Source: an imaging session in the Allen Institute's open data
# Visual cortex hands a motionless picture from fast cells to slow ones

A pattern that stays still might be expected to fade from visual cortex. In this mouse it did not. When a grating appeared, one set of neurons answered within a tenth of a second and then lost most of its activity. Over the next two to three seconds another set, equally particular about the grating, came on and stayed on for as long as we could follow it, about half a minute. When the grating left, the circuit kept a faint negative of it for 15 seconds or more.

The mouse added an experiment of its own. After 35 minutes it stopped working, and a cortical beat of nearly four pulses a second, occasional for most of the task, came to fill half the time. The neurons went on reporting the gratings accurately to an animal that no longer answered.

## The circuit and the task

Primary visual cortex receives the eye's signals through the thalamus, mainly in layer 4. Layer 4 drives layers 2 and 3, which pass the result to other cortical areas. This recording followed 2,867 cell bodies in a column 400 µm wide, at eight depths from 45 to 314 µm. That range covers layers 1 to 3 and probably reaches layer 4.

The mouse, a 14-week-old male, made the calcium indicator jGCaMP8s in both excitatory and inhibitory neurons, in a form that stays in the cell body. Most of the cells are presumably excitatory. Each was sampled 9.5 times a second. Activity is given as percent ΔF/F, the rise in fluorescence above a cell's baseline.

The mouse was at an early stage of learning to lick for water when a picture changes. At this stage the standard protocol shows static black and white stripes with no blank between them (Frontiers in Behavioral Neuroscience, 2020, PMC7324787). There were four gratings: vertical, horizontal, and the negative of each, with black and white swapped. Each of the 290 changes turned the stripes by 90 degrees. A grating stayed for a median of 9 seconds and at most 59.

The mouse had partly learned the rule. While working it caught 82 of 130 changes (63%), where its spontaneous licking would have caught about 32%. It also spoiled 69% of trials by licking too soon. All measurements below come from this one hour in this one animal.

## 1. Early cells fade as late cells build

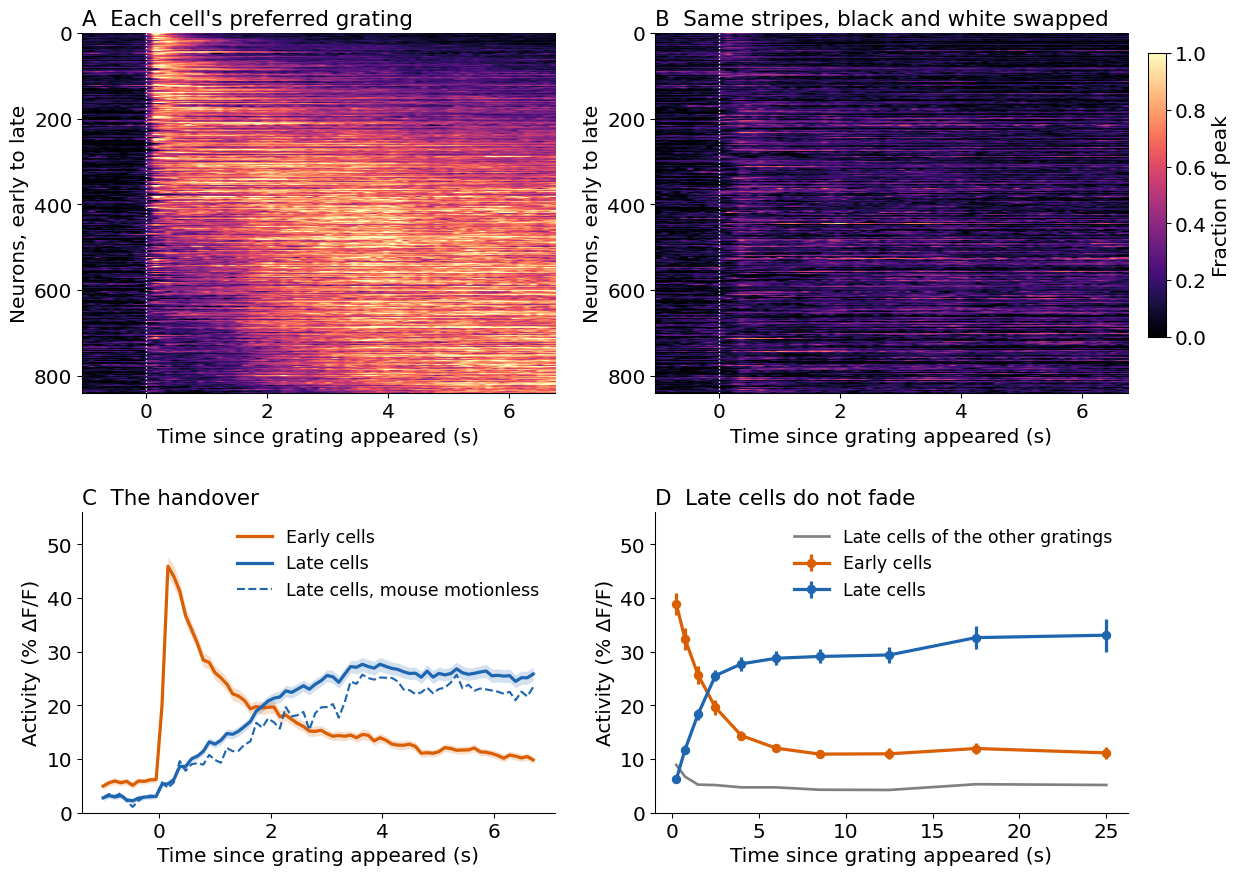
*A, B: 841 neurons, chosen and ordered on half the trials and shown on the other half. C, D: averages for the two ends of that order. D covers the working period. Bands and bars in all figures are standard errors across trials.*

About half of the neurons clearly preferred one grating, 1,388 by the threshold used here. None did when the grating labels were shuffled. These cells formed a continuous range from fast to slow, and it helps to name its ends. Early cells, 12% of all neurons, were at least twice as active in the first half second as 3 to 6.5 seconds later. Late cells, 14% of all neurons, did the reverse. Another 22% lay in between.

Early cells began to respond about 50 ms after the screen changed. They peaked at 46% ΔF/F within 0.2 seconds and later sank to 12%. Late cells reached only 7% in the first half second, took 1.3 seconds to climb halfway, and levelled off at 26%. They showed no sign of tiring. While the mouse worked, they stood at 28% after 3 to 5 seconds and 33% after 20 to 30 seconds, although only 11 test presentations lasted that long.

Each cell kept its place in the order. Its timing in one half of the trials predicted its timing in the other with a rank correlation of 0.92.

The most active cells therefore changed, but the message stayed readable in much the same way. With the fading glow of the previous grating discounted, the early and late patterns across cells correlated at 0.4 to 0.5, whereas each matched its own repeats at about 0.9. Either pattern identified the grating on about 95% of held-out trials or more. A readout built for one still scored about 90% on the other, against a chance level of 25%. A downstream area could thus follow the picture through the handover with one fixed set of connections.

Licking and running do not explain the slow rise, because late cells also climbed when the mouse was motionless, reaching halfway in 1.6 seconds. The surrounding tissue did not share it, though a contribution from the eyes or pupils cannot be excluded. The indicator explains only part of it. Late cells lost half their signal within about 0.3 seconds of their grating leaving, so the indicator can follow faster changes. Their estimated firing rose sooner than their fluorescence but still took one to two seconds to near its plateau.

Other work offers a mechanism. During ten seconds of drifting gratings, some layer 2/3 cells weaken while as many strengthen, depending on their balance of input from parvalbumin and somatostatin interneurons (Heintz and colleagues, 2022, PMC8873261). This session shows a similar division with a picture that does not move. My guess is that the onset recruits inhibition that holds the late cells down, and that they emerge as it wears off.

## 2. The cells care which stripes are black

A pure orientation detector would treat a grating and its negative alike. Most of these cells did not. Among the selective neurons, 82% gave the negative less than half the response they gave their favourite. Late cells averaged 26% ΔF/F for their own grating, 6% for its negative and 4% for the perpendicular ones. Picking cells for a single favourite exaggerates this. Yet among cells picked only for orientation, 58% still showed a twofold preference in the late period, and 41% did at onset.

The column thus held four largely separate groups, one per grating, and they were intermingled. Selective cells within 50 µm of each other sideways shared a favourite 28% of the time, and distant ones 27%. Selective cells grew more common with depth: 24% of neurons above 100 µm, 46% between 100 and 200 µm, and 59% below. Late cells made up a quarter to a third of them in each zone. A similar rise in responsiveness with depth is known (eNeuro, 2020, PMC7092962).

The sustained signal was steady only in the group. A typical late cell produced brief events, about 0.4 seconds long and 70% ΔF/F high. It was detectably active for a fifth of the time its grating was held, and showed no late event on about three presentations in ten. Across the whole column, about 8% of neurons were active at any instant just after a change, and 6% seconds later.

This sensitivity to black and white is the behaviour of classical simple cells, whose receptive fields have separate light and dark zones. It suggests that late cells are driven by the actual layout of light on the retina. It also suggests that the eyes usually stayed within a fraction of a stripe of the same position.

## 3. A departed grating leaves its negative behind

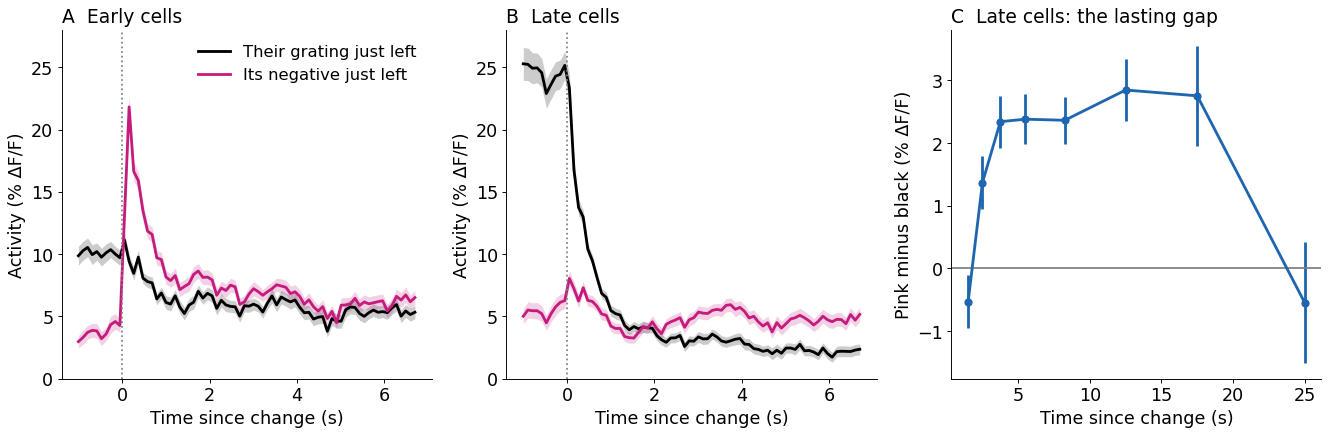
*Cells are shown while a grating perpendicular to their favourite takes the screen. The black and pink lines differ only in which grating came before. The last point in C rests on 12 presentations.*

Early cells responded when the negative of their favourite disappeared, even though its replacement had the wrong orientation for them. They averaged 17% ΔF/F in the next half second, against 9% when their own favourite disappeared. That much is expected of a cell that senses local changes in light, since removing a dark stripe resembles adding a bright one. It means that the onset response partly reports the difference between two pictures. In 40% of early cells, even the response to the favourite depended on which grating it replaced.

Late cells carried a lasting trace. At first, those that had just been driven remained brighter as their calcium cleared. After about two seconds the order reversed. From 3 to 6.5 seconds, late cells that preferred the negative of the departed grating stood at 4.9%, and those that preferred the departed grating itself stood at 2.6%. This gap is about a tenth of a real response, and twice what early cells retained by then. It was still there at 15 to 20 seconds (30 test presentations, p < 0.01). Beyond that, few trials remained and the gap was unreliable.

The gap appeared in seven of the eight possible transitions and grew with how long the old grating had been shown (rank correlation 0.32). It was present, though less than half as large, when the mouse was motionless. Five to six seconds after a change, the population still revealed which of the two possible gratings had come before on 82% of trials, where chance is 50%.

Leftover calcium would have the opposite sign. The trace looks instead like a negative afterimage. Retinal ganglion cells are known to rebound after a steady picture is removed, and cortex may add to the effect (Scientific Reports, 2017, PMC5253736). The source here may be slow adaptation in the retina or thalamus. However, lasting fatigue of the cortical cells that had just been active could produce the same gap. Nothing here shows that the mouse perceived an afterimage.

## 4. A 3.7 Hz rhythm takes over the column as the mouse gives up

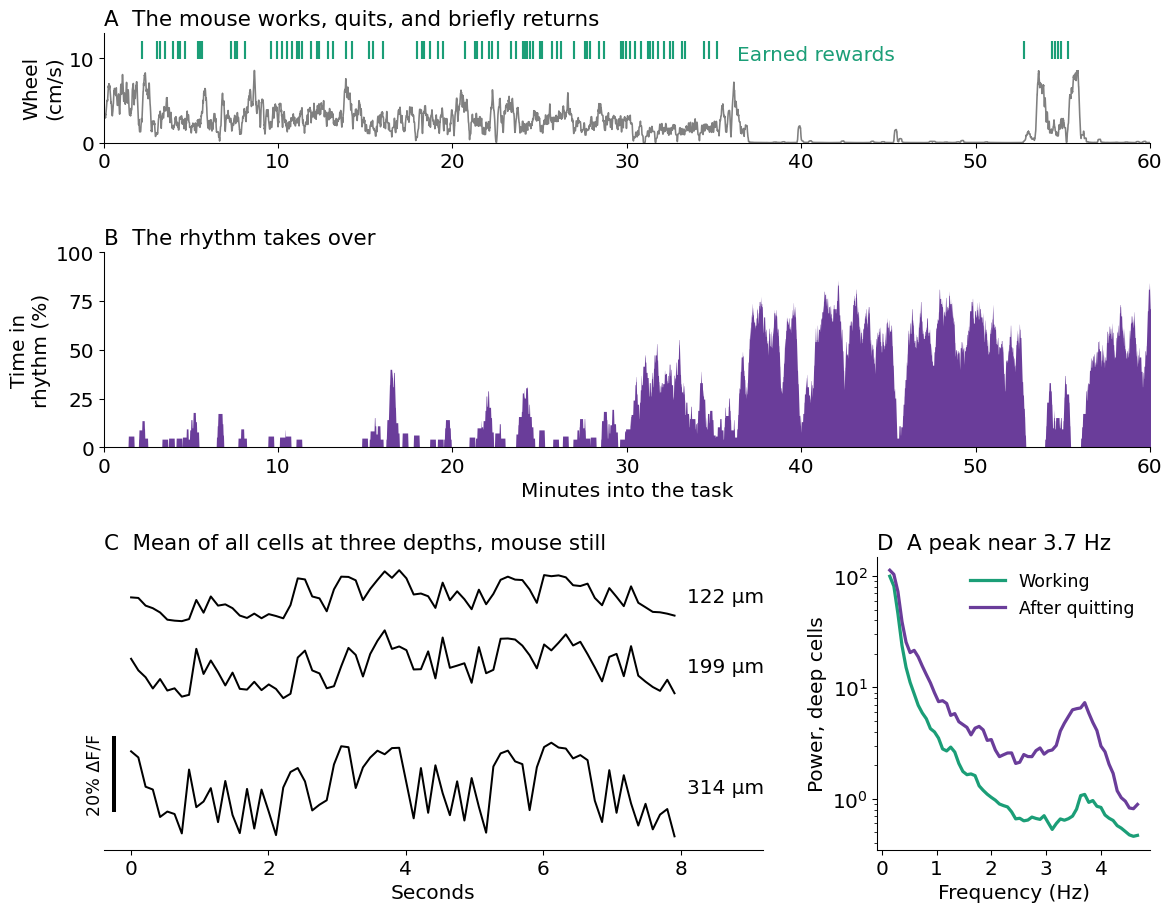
*Rhythmic bouts are stretches in which the deeper cells' 3 to 4.4 Hz fluctuation exceeds nearly anything seen during movement. C is an example with no change on the screen.*

The mouse stopped answering at minute 35 and, apart from one brief return, sat still from minute 37 to the end. In that quiet period it ignored all 108 changes at which it could have earned water. It still licked after nine of the ten free drops that the task gave after runs of misses, so it was not simply asleep throughout.

Its neurons now alternated between stretches of steady activity and bouts of synchronous pulses at 3.7 Hz. A typical bout lasted 1.5 seconds. Bouts filled 8% of the working period and 55% of the quiet period. When the mouse roused itself around minute 53 and earned six more rewards, they fell back to about 9%.

Stillness alone does not account for this. During pauses in the first half hour, the rhythm occupied 14% of the time. During pauses in the last five minutes of work it occupied 48%, although the mouse still caught 15 of 24 changes. The cortex shifted before the mouse stopped answering, though this was a single transition noticed after the fact.

Nearly every cell took some part, and deep cells took most. Their coherence with the population, on a scale from 0 to 1, rose from 0.15 at 84 µm to 0.38 at 314 µm. Cells in the top three planes lagged those at 199 µm by roughly 10 to 20 ms, but the deepest cells also lagged by about 10 ms, so there was no simple upward wave. An ignored change made the rhythm more likely one to two seconds later, raising it from 57% to 74% of the time. A free drop of water cut it to about 10%.

Breathing or heartbeat could shake the tissue rhythmically, but shaking should brighten some cells and dim others. Here more than 99% of participating cells moved in the same direction. The rhythm also survived removal of the surrounding glow. Its timing across the successively scanned planes fitted a true 3.7 Hz rhythm and not a faster one disguised by slow sampling.

In other studies, quiet mice with small pupils show a 3 to 6 Hz rhythm in visual cortex while thalamic relay cells fire rhythmic bursts (Cerebral Cortex Communications, 2021, PMC8152899). A thalamic source would explain why the cells nearest the input layer followed it best. That remains an inference, since the thalamus was not recorded.

## 5. The animal's state sets the strength of the held picture

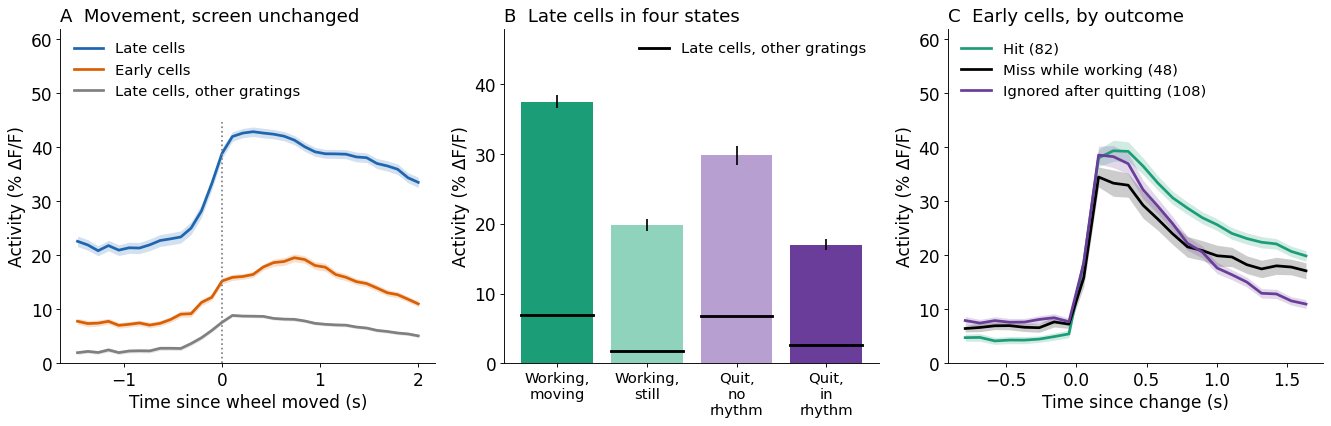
*A: 151 movements, each beginning at least five seconds after a change. B: late cells with their favourite on the screen for more than three seconds. C: early cells meeting their favourite, with trial counts.*

The working mouse moved in short lunges on its wheel, and 94% of these came with licks, so the effects of the two cannot be separated. On average a lunge stirred the column more than a change of grating did. Mean activity rose from 4% to 11% ΔF/F with a lunge, and from 5% to 9% with a change. Of all neurons, 72% rose and under 2% fell. The rise began about 0.3 seconds before the wheel turned.

This surge favoured the picture on the screen. Late cells preferring the current grating went from 22% to 41%, while those preferring other gratings gained only 6 to 7 points. Early cells went from 7% to 18%, far short of their onset response. Movement therefore amplified the late pattern without restarting the sequence, which argues against a large eye movement simply refreshing the picture.

The motionless cortex had its own high and low settings. After the mouse quit, late cells averaged 30% between rhythmic bouts and 17% within them, and the rest of the column rose and fell with them. Pauses during work were almost as low, at 20%, even without the rhythm. Overall, quitting cost late cells only about a sixth of their activity. The message survived the lower setting. Less than half a second of population activity identified the held grating 96% of the time during movement and 99% of the time during the rhythm.

State also altered which cells contributed. The late pattern correlated at 0.82 to 0.87 between stretches of the same state, but at only about 0.6 between working and quiet. The onset pattern shifted too, from 0.79 within a state to 0.63 across states. During the brief return the late pattern resembled the working one more than the quiet one (0.65 against 0.45), and the focus ended the session within 1.5 µm of where it began. Slow drift is therefore an unlikely explanation.

Movement is well known to raise the gain of mouse visual cortex, and the early start of the surge points to an internal arousal or motor signal. Pupil size and gaze were not available, however. Either could change with state and alter what these cells see.

## 6. The cortex still reports the changes that the mouse ignores

Between 0.1 and 0.3 seconds after a change, before most licks, early cells reached 39% ΔF/F on hits. They reached 38% on the changes ignored after quitting. The onset pattern identified the new grating on 95% of hits, 96% of misses during work and 98% of ignored changes.

Even the rhythm did little to the onset. In the quiet period, early cells reached 38% when a change followed a bout and 40% otherwise. The working mouse caught 16 of the 20 changes that followed one. Oscillations at 3 to 5 Hz have been reported to reduce visual responses (Einstein and colleagues, 2017, PMC5444194). Here the rhythm went with a weaker sustained signal, while an abrupt change of a large, high-contrast pattern broke through nearly intact.

Response size was only loosely tied to success. Misses during work drew 34%, which was not reliably less than hits (p = 0.08). Once prior movement and grating were taken into account, hits exceeded misses by about 10 points. However, cells with no favourite grating also rose more on hits, and allowing for this column-wide rise left an unreliable 4 to 6 points. Much of the excess may be the surge that precedes a lick. Prior movement itself mattered a good deal: the mouse caught 71% of changes that found it still and only 5 of 21 that found it moving. Yet early cells responded more strongly when it was moving, at 46% against 37%.

So it is unclear whether the strength of the visual signal tipped any trials while the mouse was trying, and it cannot explain why the mouse stopped. That failure probably lay downstream, perhaps in circuits that weigh thirst and turn a detected change into a lick.

## What this suggests

This column seems to keep two overlapping accounts of the screen. Early cells stress how the picture has just changed. Late cells report what is still there, with a small bias against what was there before. Both accounts remain accurate whether or not the mouse is working. Movement strengthens both, raising the onset response by about a quarter and nearly doubling the sustained one. Recording the same cells over later training, with the eyes tracked and the interneurons identified, would show whether the late cells are a fixed feature of the circuit or a product of experience with these four pictures.

